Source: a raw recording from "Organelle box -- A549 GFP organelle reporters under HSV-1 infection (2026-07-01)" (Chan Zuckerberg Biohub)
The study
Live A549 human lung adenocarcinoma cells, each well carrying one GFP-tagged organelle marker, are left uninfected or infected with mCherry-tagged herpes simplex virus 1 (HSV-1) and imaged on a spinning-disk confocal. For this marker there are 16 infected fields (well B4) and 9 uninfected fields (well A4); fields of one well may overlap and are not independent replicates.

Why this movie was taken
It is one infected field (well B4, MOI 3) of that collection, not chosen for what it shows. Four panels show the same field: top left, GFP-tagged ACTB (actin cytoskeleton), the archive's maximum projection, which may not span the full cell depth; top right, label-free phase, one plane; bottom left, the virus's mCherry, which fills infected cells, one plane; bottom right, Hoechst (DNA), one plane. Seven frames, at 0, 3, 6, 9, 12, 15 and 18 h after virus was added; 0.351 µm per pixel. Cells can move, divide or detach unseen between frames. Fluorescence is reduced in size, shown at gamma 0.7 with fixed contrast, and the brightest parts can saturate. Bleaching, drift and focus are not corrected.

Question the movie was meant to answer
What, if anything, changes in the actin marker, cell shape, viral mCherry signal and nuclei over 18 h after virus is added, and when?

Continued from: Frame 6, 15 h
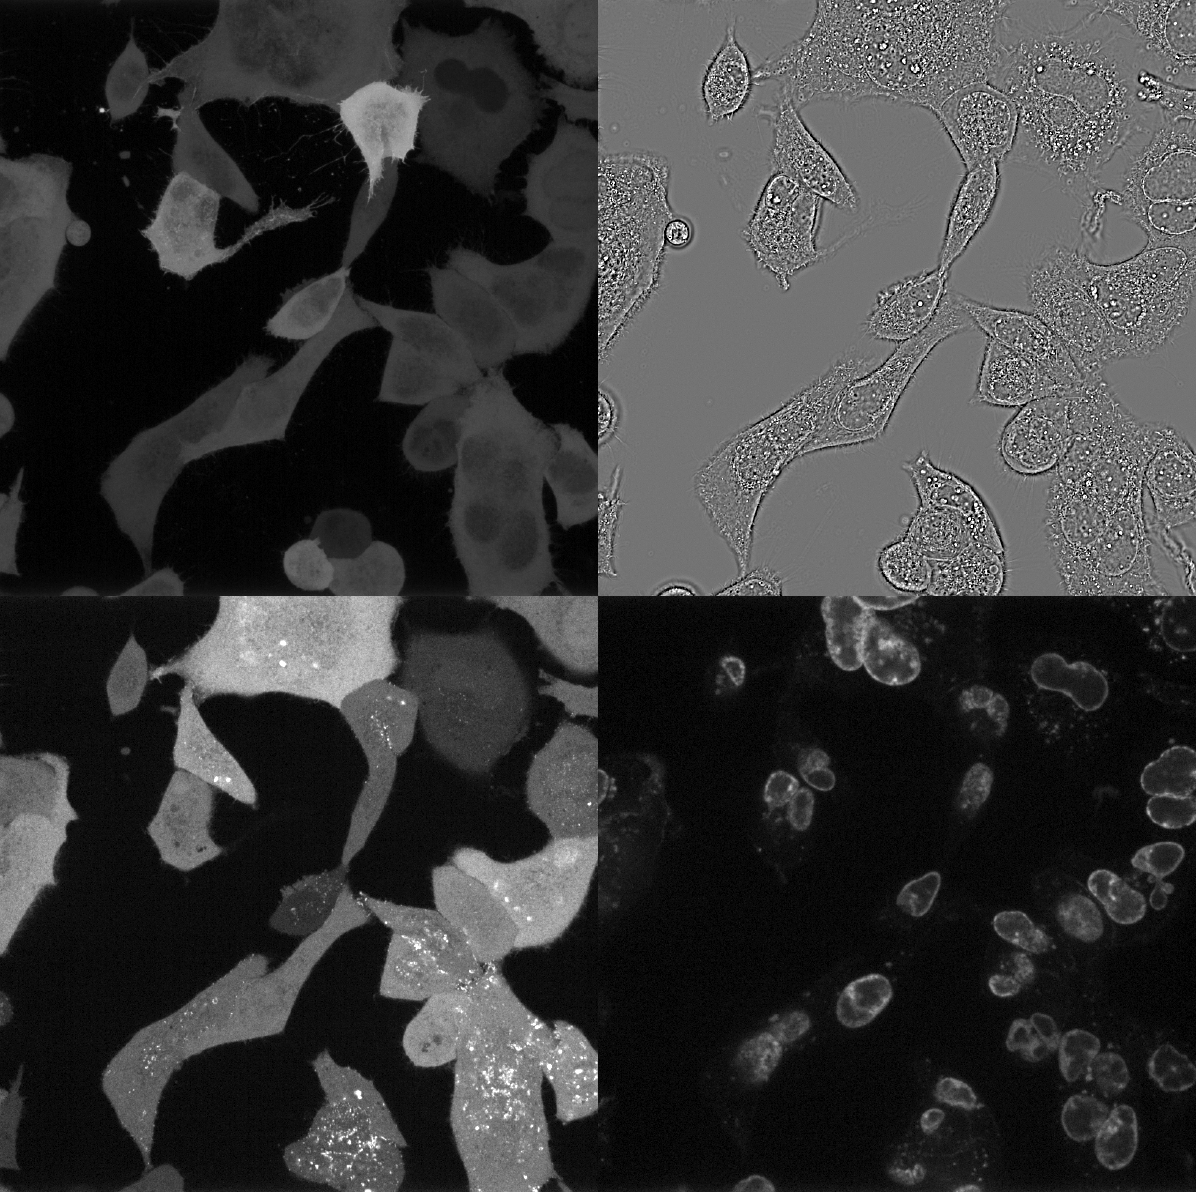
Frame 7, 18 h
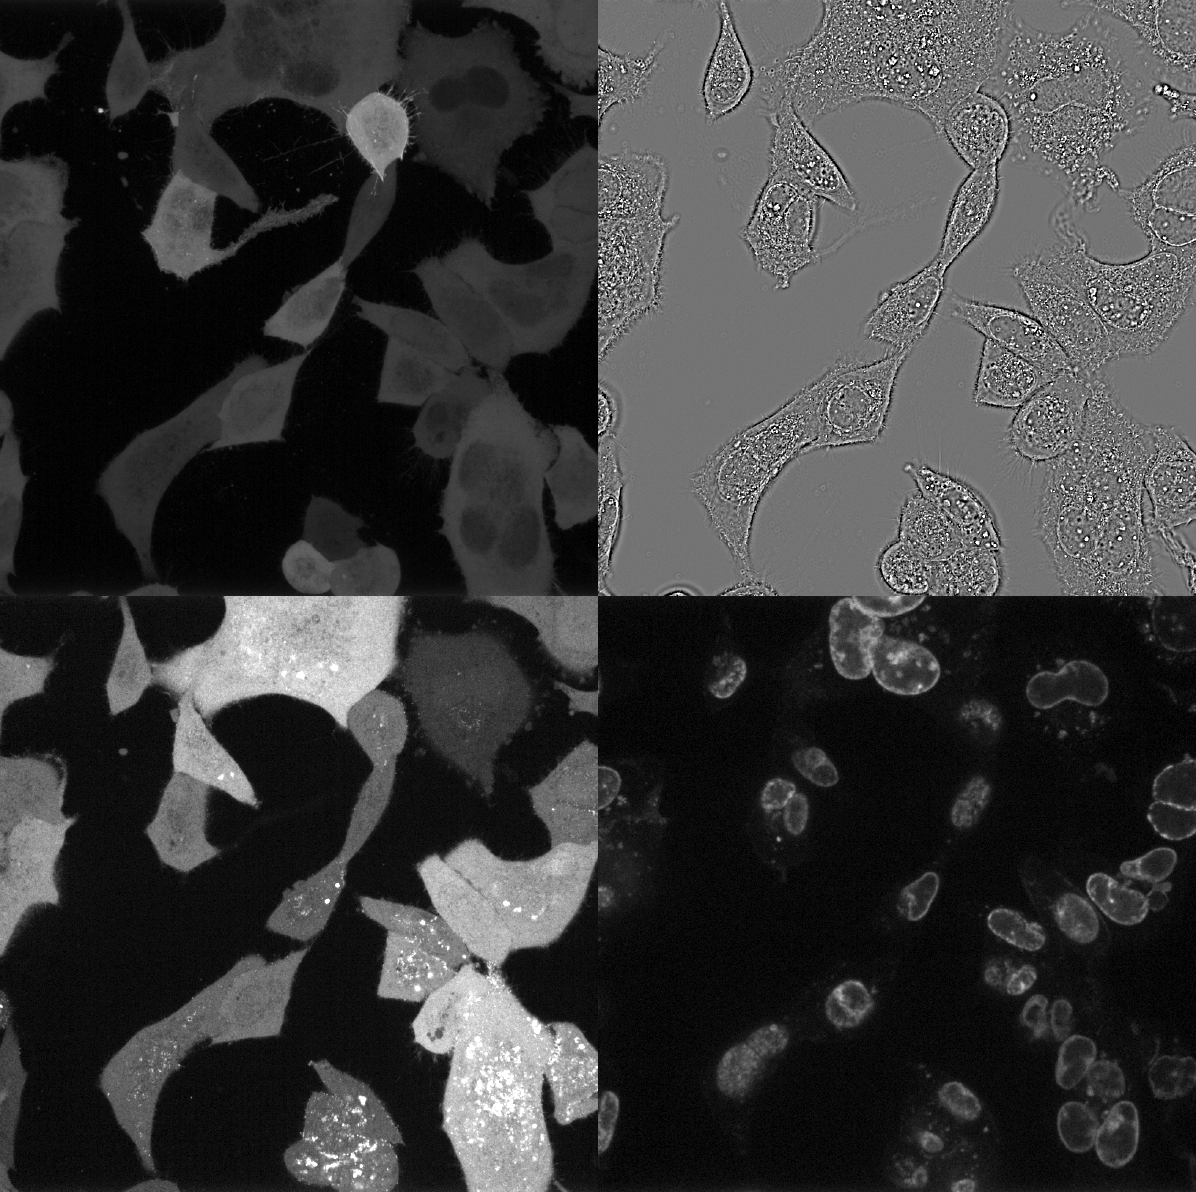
The infected cells are still accumulating viral reporter, and most remain attached at 18 h. mCherry rises further in the multinucleate body and in the former laggard, which is catching up. Puncta are brighter in the multinucleate body, but their number and size have changed little since 15 h, and saturation makes the brightest look larger. Retained cytoplasmic mCherry argues against widespread membrane rupture.

Actin-dependent shape change continues in both directions. The ACTB-bright teardrop rounds up with fine spikes, while the small spindle cell lengthens against its large neighbour. The angular cell's process fills in to the place where its fine branches ended at 15 h, so it is still extending rather than withdrawing, whereas one of the lower elongated pair withdraws the arm that reached the central junction. That pair keeps distinct ACTB levels across its border, while the four-nucleus body remains borderless.

ACTB stays mostly diffuse. The teardrop has lost about a third of its ACTB brightness since 9 h. The brightest cells in uninfected fields dim much less, so bleaching alone is an unlikely explanation; thinning or falling host synthesis could add to it.

The nuclei of the large, bright, several-nucleus cell stay swollen, with Hoechst at their rims, fitting expanded replication compartments; in other cells, HSV-1 nuclei also enlarge late (PMC6832731). Other nuclei remain mottled, so nuclear progression is uneven, though focus contributes.

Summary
A549 cells hold their shape through actin that cycles between monomers and filaments, while HSV-1 expresses its genes and, from other work, copies its DNA in nuclear compartments that displace chromatin (PMC6832731). At 0 h the cells were spread in islands without detectable mCherry. Margins drew in by 3 h, and by 6 h most cells were compact, spindle-shaped or round, with cell cover down from about 75% to 42% of the field. Some left ACTB-bearing strands, probably retraction fibres, and several blebbed at 3–6 h. mCherry first appeared weakly in a few cells at 6 h, rose strongly in some at 9 h, reached almost all by 12 h and included the last laggard at 15 h. Puncta were already present in one cell at 6 h, multiplied to 12 h and coarsened by 15 h. Individual cells respread from 9 h while reporter rose, but cover recovered only to about 47%. An angular cell and a three-nucleus spindle became one borderless four-nucleus body from 12 h, probably by fusion. Hoechst rims around dim interiors became common from 9 h and several nuclei enlarged, fitting replication compartments. Most cells present at 9 h remained attached at 18 h.

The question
The movie, read beside uninfected fields, answers much of it. It clearly times viral expression: undetectable at 0 and 3 h, weak at 6 h, nearly field-wide at 12 h and still rising at 18 h. Cell shape changes earliest, with retraction at 3–6 h and limited respreading afterwards. Three uninfected fields instead spread to cover 90–99%, and some of their cells divided; no mitotic figure was seen in the infected field. A second infected field retracted too. Retraction therefore goes with infection, although each condition is a single well. A strong nuclear rim is present in one cell at 3 h, another by 6 h, and in about a quarter to a third of measurable nuclei from 9 h, against about a tenth or fewer in uninfected fields. ACTB shows spikes and probable retraction fibres but no consistent filament loss. The brightest ACTB signal falls by about 45% over 18 h, more than in uninfected fields (a 20% fall to an 8% rise), so bleaching alone is an unlikely explanation. Three-hour gaps limit cell tracking.

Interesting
1. Cells retract before most show reporter, then some respread as it rises. Entry signalling, early viral genes or inoculation stress could trigger this. The sequence is clear and absent from uninfected fields; its cause is not known. Test UV-inactivated virus and mock inoculum, imaging every 10 minutes through the first 9 h.

2. Reporter is organised differently between cells: one large several-nucleus cell is bright but mostly smooth, while the four-nucleus body and its neighbours are crowded with puncta. Total reporter therefore may not set puncta number; assembly stage or lysosomal sequestration might. I am confident of the difference, not its meaning. Stain for capsid, glycoproteins and LAMP1.

3. The bilobed-nucleus cell shows a Hoechst rim by 3 h, about 1.6 times its interior, rising to nearly 3 times at 12 h as the nucleus grows. Yet it has little mCherry until 12 h and ends near a third of the field's typical level. Nuclear remodelling may precede detectable reporter, or this nucleus may simply have been unusual. Confidence is low, from one cell. Stain for ICP4 and ICP8 in z-stacks, with and without a viral polymerase inhibitor.

